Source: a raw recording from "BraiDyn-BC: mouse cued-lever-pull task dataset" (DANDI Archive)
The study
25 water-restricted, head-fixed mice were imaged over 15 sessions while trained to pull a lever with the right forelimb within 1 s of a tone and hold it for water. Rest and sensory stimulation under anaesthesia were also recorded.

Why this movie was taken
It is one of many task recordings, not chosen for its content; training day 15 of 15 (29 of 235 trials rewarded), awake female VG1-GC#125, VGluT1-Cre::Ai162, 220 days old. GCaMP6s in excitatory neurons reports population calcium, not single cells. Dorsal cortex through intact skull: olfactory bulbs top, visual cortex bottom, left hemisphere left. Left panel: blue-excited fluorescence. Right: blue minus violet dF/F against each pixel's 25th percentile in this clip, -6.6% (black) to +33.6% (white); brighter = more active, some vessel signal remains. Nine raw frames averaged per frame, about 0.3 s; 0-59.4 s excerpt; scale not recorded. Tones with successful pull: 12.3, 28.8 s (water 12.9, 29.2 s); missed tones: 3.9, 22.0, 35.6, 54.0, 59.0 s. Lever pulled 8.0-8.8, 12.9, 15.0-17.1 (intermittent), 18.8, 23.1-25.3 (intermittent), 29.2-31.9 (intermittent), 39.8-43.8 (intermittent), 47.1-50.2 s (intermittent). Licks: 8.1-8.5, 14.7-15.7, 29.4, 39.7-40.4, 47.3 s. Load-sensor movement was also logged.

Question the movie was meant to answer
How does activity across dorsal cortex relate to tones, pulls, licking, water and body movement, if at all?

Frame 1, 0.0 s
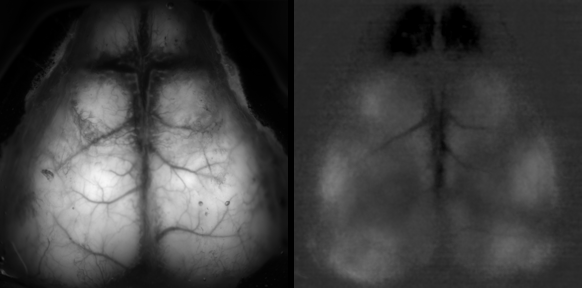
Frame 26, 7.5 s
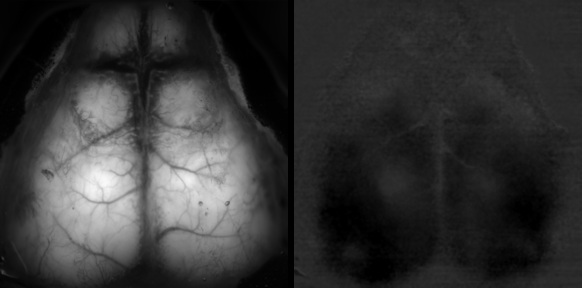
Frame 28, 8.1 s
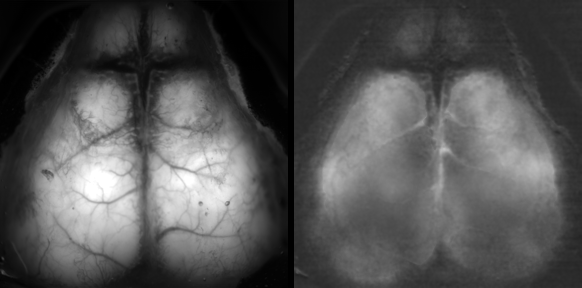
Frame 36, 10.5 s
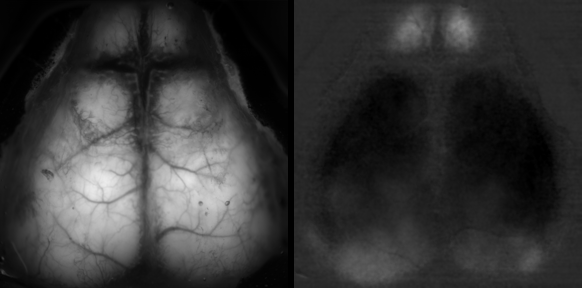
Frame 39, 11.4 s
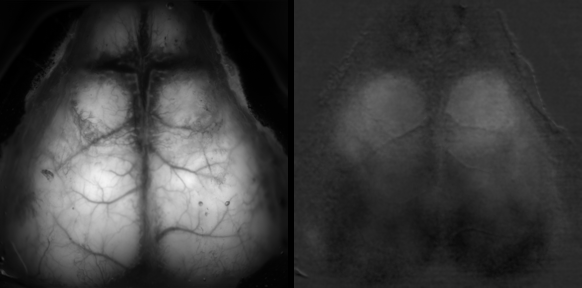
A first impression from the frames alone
Midline network waves coincide with silent olfactory bulbs. When a medial band dominates cortex (1.5, 6.6, 54.3 s, and weakly 45.3-45.6 s) the bulbs are at or below reference. This differs from the noted bulb-frontal alternation, because it concerns a medial network and bulb troughs. Medial frontal and retrosplenial cortex belong to the rodent default-mode-like network. A quiet-breathing, inward-directed state is my inference. The medial bands at 28.2-28.8 s accompany bulbs near reference, so the coupling may be partial.

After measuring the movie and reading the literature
Smell centres dip when midline cortex leads
In a one-minute recording from one mouse, the olfactory bulbs were dimmer than their reference level at 12 of 15 moments when midline cortex stood out from the sides, but in recordings from five other sessions this was much less regular and may largely reflect the bulbs brightening later than cortex.

What was not tested comes first: no airflow, pupil or face video was available, so neither breathing nor an inner state was measured. Stillness rests on lever, lick and 2 s load means.

The coincidence itself is real in the main movie. The strip beside the midline brightens at the stated times while both bulbs sit below reference. Bulbs are below reference at 12 of 15 medial-led peaks, against 27% of all frames; only 5 of those peaks have a clearly raised medial signal, and the bulbs are low in all 5. Across frames r = -0.54. The reader's refutation test was still frames: opposition persists (r = -0.43, p = 0.011) and survives dropping the two long quiet episodes. Strips near the midline are negative and intermediate strips positive, so this is not a whole-cortex effect. Blue fluorescence alone shows it, and image motion is below 0.1 pixel.

Elsewhere it is looser. All five other recordings share the sign, three beyond chance. Bulbs are below reference at 30 of 62 medial-led peaks and below their own median at 48 of 62. A sequence explains much of this: medial cortex tends to lead lateral cortex and bulbs follow mean cortex by 0.6-1.5 s, so a medial lead marks a moment before the bulbs rise. After allowing for lagged cortex and behaviour, opposition remains clear in 2 of 6 movies, is weak in the same mouse's two earlier sessions, and reverses in two. Even in the main movie the residual falls to -0.33, and -0.17 in the second half, if cortical leads are included.

The inward-directed, quiet-breathing reading is therefore only partly supported. Six of 15 main peaks have neither movement nor tone nearby, and bulbs are low in five. But bulbs were low in none of three such peaks elsewhere, and in other mice medial peaks cluster at lever and lick onsets. Bulb calcium follows sniffing in awake mice, so reduced sampling is possible.

The source paper describes bulb and retrosplenial traces sharing the pupil's time course around pulls, and its figures could not be seen. The nearest known result is a breathing-related fMRI network including midline cortex in sedated rats. Ten searches found no report of bulb troughs during midline-led activity; that is a limited search. The evidence covers six one-minute excerpts from three mice. Full sessions with pupil and face video would decide between sequence and state.

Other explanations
Pure phase lag: explains the common sign and the reversals after lag modelling; fails to absorb the residual in 2 of 6 movies. 60% as main cross-movie cause.

Still/active confound: main bulb follows load (r 0.58). Against, still-frame and partial r persist. Load is only 2 s means. 25% as sufficient in the main movie.

Tone or movement-preparation signal in medial cortex: fits other mice. Main movie shows no enrichment (tone 3/15 vs 2.5 expected; onset 6/15 vs 5.1). 15% there.

Part of the already noted bulb-frontal alternation: frontal is also negative with global removed (main -0.43; same mouse -0.65, -0.50), and adding frontal helps prediction more than the medial index in both same-mouse sessions (0.58 to 0.64, 0.29 to 0.31). Against, in main still frames frontal is -0.01 while medial is -0.44 and -0.36, and adding frontal gives 0.19 to 0.20 versus 0.44. 35%.

Blood flow, sinus, motion or off-brain artefact: under 5%.

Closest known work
Nearest: PMC9645809 (opened, passages read). Slow breathing variation in lightly sedated rats relates to an fMRI network with cingulate, retrosplenial and piriform cortex. Same idea of breathing tied to a midline network; differs in species, state and signal, with no bulb activity measured in the passages. Left as new: bulb and midline cortex imaged together in awake mice, opposite in sign in quiet periods of one recording.

PMC12307678 (source, opened in part): same data; OB and retrosplenial rise together with pupil around pulls; no medial-minus-lateral or trough analysis seen.

PMC9931216 (opened, passages): rat cingulate, prelimbic and retrosplenial GCaMP act as a default-like network with cyclic states; no olfactory-bulb match.

PMC8007577 (opened, passages): respiration drives rat brain LFP most in quiet waking; LFP coherence, not mean bulb level, and no support for quiet breathing meaning decoupling.

PMC3610170 and PMC7378796 (opened, passages): bulb calcium follows sniffing in awake mice; no cortex imaging.

PMC13313688 (opened, passages): retrosplenial is first to show context discrimination in a whisker task; midline cortex in task use, no bulb.

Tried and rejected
Rejected explanations: subtraction artefact; motion, off-brain signal; saturation, duplicate frames; the two long quiet episodes alone, and slow drift.

Could processing have made it? The 25th-percentile reference puts about a quarter of frames below zero by construction, so 'silent' means lowest quarter, not no activity; correlations do not depend on it. Nine-frame averaging does not explain it: 0.9 s bins give r -0.59. Slow GCaMP6s decay could help shape the valley and the lag. A 59.4 s excerpt gives few independent events and may be untypical. Subtracting lateral from medial lets lateral dips count as medial dominance: 10 of 15 main peaks lack a clearly raised medial signal.

Measurements against my reading:
- Absolute medial signal correlates positively with bulb in 3 of 6 movies (0.21-0.52).
- Outside the main movie the strict count is 30 of 62 peaks, and 12 of 35 for peaks with raised medial signal.
- VG1-GC#124 day 8: r -0.18 (p 0.11), still -0.07 (p 0.43), troughs p 0.49, and lowest-fifth bulb frames have the index above zero less often than all frames (0.38 vs 0.49).
- Still r in rec_16130798 is -0.21 (p 0.14) and in rec_16130674 -0.48 (p 0.056).
- Bulb was not below reference at any of 3 quiet medial peaks outside the main movie.
- Retrosplenial half alone in the same mouse's sessions: -0.06 and 0.01.
- Lag-corrected residual reverses in 2 movies; adding the index worsens held-out prediction in both same-mouse sessions (0.58 to 0.57, 0.29 to 0.26).
- Main residual with leads: -0.33, second half -0.17.

A check failed on a library argument; rerun in a check.

